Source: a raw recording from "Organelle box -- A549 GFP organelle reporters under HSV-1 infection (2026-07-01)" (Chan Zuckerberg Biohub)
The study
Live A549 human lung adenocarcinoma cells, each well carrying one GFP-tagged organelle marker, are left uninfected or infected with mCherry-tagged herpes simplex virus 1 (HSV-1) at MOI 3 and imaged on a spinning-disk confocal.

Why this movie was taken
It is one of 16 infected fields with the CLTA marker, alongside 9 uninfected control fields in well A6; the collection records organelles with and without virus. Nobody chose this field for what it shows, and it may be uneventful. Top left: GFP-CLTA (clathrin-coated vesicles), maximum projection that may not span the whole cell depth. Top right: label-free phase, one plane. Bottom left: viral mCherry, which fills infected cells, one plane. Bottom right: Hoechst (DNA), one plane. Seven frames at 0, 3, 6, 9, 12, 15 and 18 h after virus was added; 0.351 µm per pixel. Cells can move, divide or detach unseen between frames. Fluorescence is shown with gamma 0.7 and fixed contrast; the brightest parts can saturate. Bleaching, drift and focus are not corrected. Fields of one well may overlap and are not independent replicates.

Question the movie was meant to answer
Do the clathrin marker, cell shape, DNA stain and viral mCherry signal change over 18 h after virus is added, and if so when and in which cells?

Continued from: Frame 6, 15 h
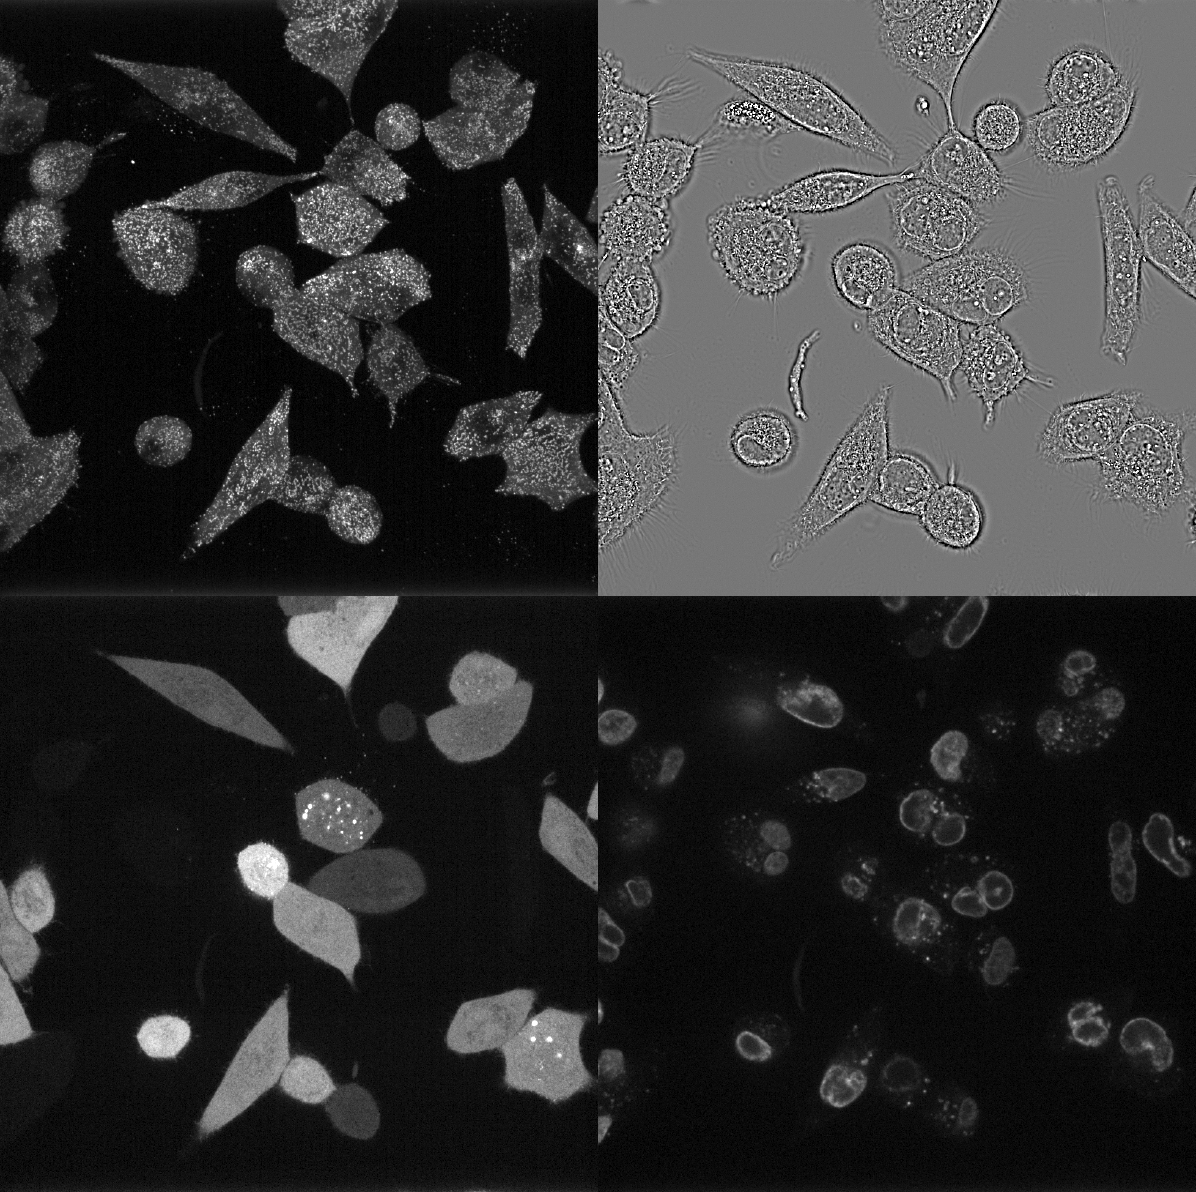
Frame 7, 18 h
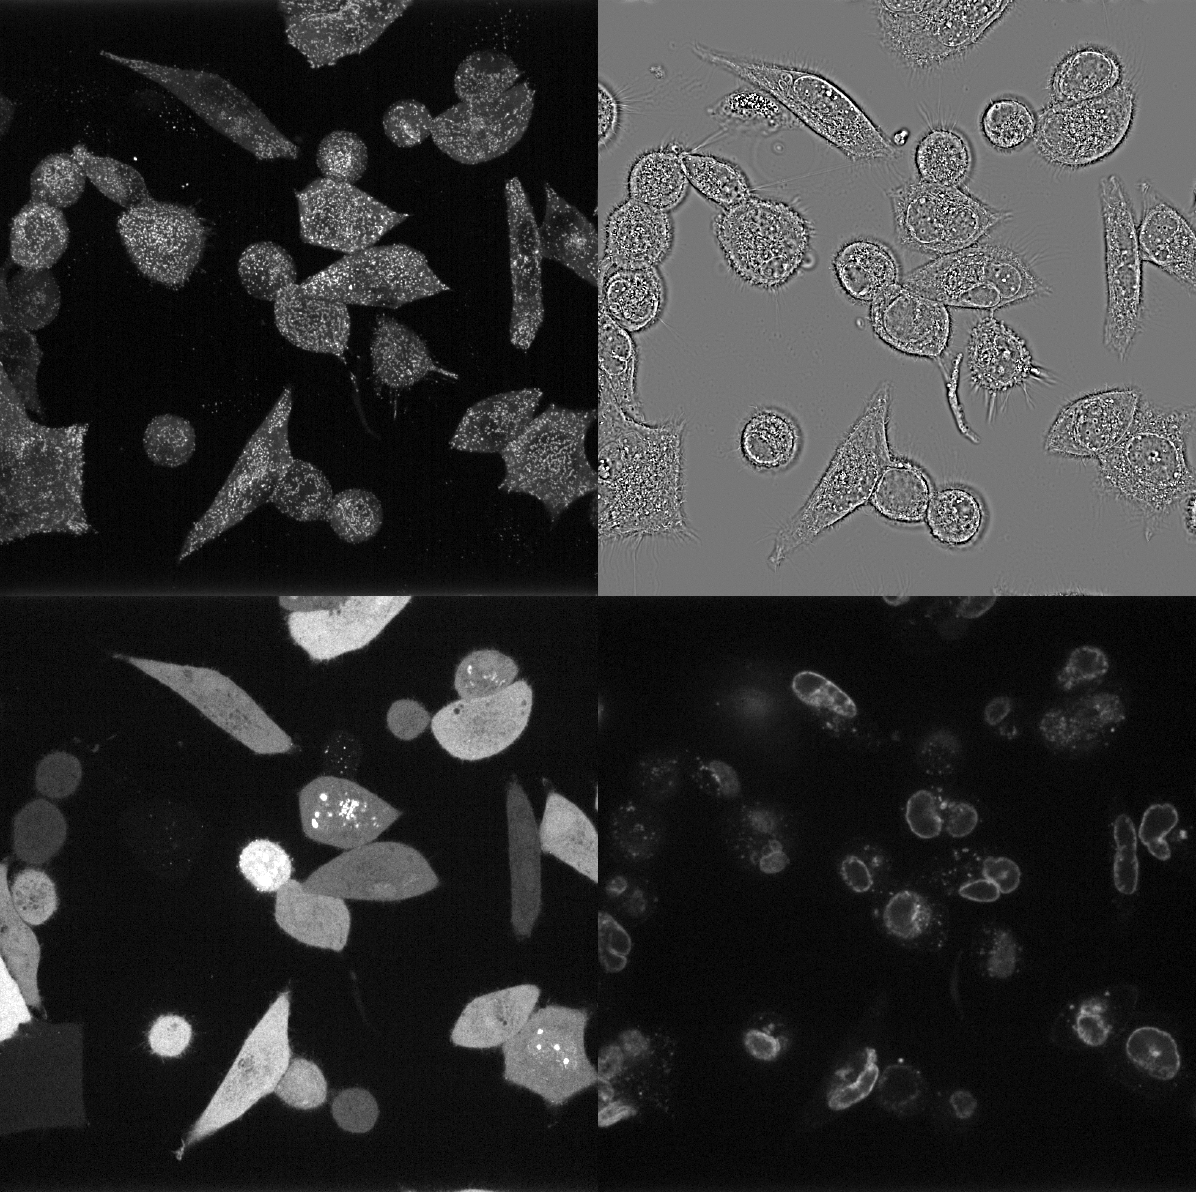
HSV-1 expression is still climbing in the late cells while earlier positives mostly keep brightening. Two rounded cells at the left edge, the narrow cell at the right and the spread lower-left cell, all at the threshold of detection at 15 h, are now clearly though weakly positive. The narrow cell's nucleus has become hollow over the same hours, so chromatin rearrangement and reporter advanced together there, and neither can be placed first. Most sharply focused nuclei are now hollow-looking. The spiky cell below the central group is an exception on both counts: it still has no detectable mCherry, and its nucleus is not hollow. It may be uninfected or arrested early, yet it has retracted with the rest.

In the central punctate cell, mCherry puncta have gathered into a cluster, and the rounded cell at upper right has gained some. Puncta are now brighter in the newly rounded cell above the central one, where diffuse reporter has only just appeared, and more numerous in the former blebbing body, whose diffuse signal stays weak. Puncta therefore came before or alongside a cell's own strong expression, which suggests uptake of neighbours' virus or debris into endosomes or lysosomes, though puncta in strong expressors may differ. Several positives hold mCherry-excluding vacuoles.

Retraction continues as the top cell loses its tail. CLTA puncta persist throughout, while dense juxtanuclear clusters are now scarce, so cells change shape, nuclei and perhaps coat placement without visibly abolishing coats.

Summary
A549 cells use clathrin coats at the plasma membrane, Golgi and endosomes, and HSV-1 reprograms these cells through the nucleus. At 0–3 h the cells formed a loose sheet with CLTA puncta, juxtanuclear CLTA clusters, textured nuclei and no detectable mCherry. By 6 h cells were rounding and retracting, with reporter at the edge of detection. By 9 h about six cells strongly expressed mCherry, and by 12 h about fifteen were positive. Late cells kept turning on through 15–18 h, probably reflecting differences in viral dose or pace. From 12 h, chromatin withdrew to the rim around dark interiors in many sharply focused nuclei, as expected if viral replication compartments displace host DNA [PMC6832731]. Rounding was sometimes reversible, since some positive cells elongated or respread. CLTA puncta kept nearly the same density per cell area to 18 h, even in strong expressors, but dense juxtanuclear clusters became scarce, so coats still assembled while their placement may have changed. Most cells remained attached, without wholesale lysis.

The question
Yes for shape, reporter and chromatin pattern; only partly for clathrin. Cell-covered area falls from about 75% at 0 h to 60% at 6 h and 34% at 18 h. In three uninfected control fields it instead rises to 90% or more, cells stay spread, mCherry stays at background and two fields still show mitoses at 18 h, so retraction goes with infection. Two other infected fields retract similarly. Rounding often precedes detectable mCherry. The reporter is clear from 9 h and reaches most cells by 18 h, although the spiky cell below the central group stays negative. Hollow, rim-stained nuclei at 12–18 h, chiefly in positive cells, are not a feature of the controls at 18 h; rounding and a single focal plane obscure their onset. General Hoechst dimming is not a viral sign, because control nuclei also lose about 35–45% of their stain. CLTA puncta do not disappear. Juxtanuclear clusters persist in controls but nearly vanish here; one other infected field keeps several, and thickness and projection change with rounding, so this remains suggestive. The fields come from one infected and one control well, which limits how firmly any change can be assigned to virus.

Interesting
1. Juxtanuclear CLTA clusters are scarce at 15–18 h even in fairly flat positive cells, such as the lower-right polygon. This could mean trans-Golgi or endosomal dispersal, or coats recruited elsewhere; in infected fibroblasts the Golgi fragments and early endosomes respread late in infection [PMC7948757]. Confidence is moderate for the pattern in this field, lower across fields, and low for the cause. Co-imaging TGN46 and an endosomal marker in z-stacks would test it.

2. Rounding can lead reporter: the right cell of the lower trio is round with background mCherry at 9 h, faint at 12 h and clear at 15 h, and a small cell near the top is round at 12 h but positive only at 15 h. Early viral proteins, entry signalling or neighbour retraction could act first. The order relative to reporter is fairly secure, the cause is not. ICP4 staining, UV-inactivated virus and a viral polymerase inhibitor would separate these.

3. Bright mCherry puncta enlarge and cluster in the central cell, while its neighbour above has specks over it at 15 h and only weak diffuse signal at 18 h. They could be lysosomal reporter, viral assemblies or material taken from neighbours. Confidence is low. LAMP1 and capsid labels, or mixing infected with separately labelled uninfected cells, would discriminate.

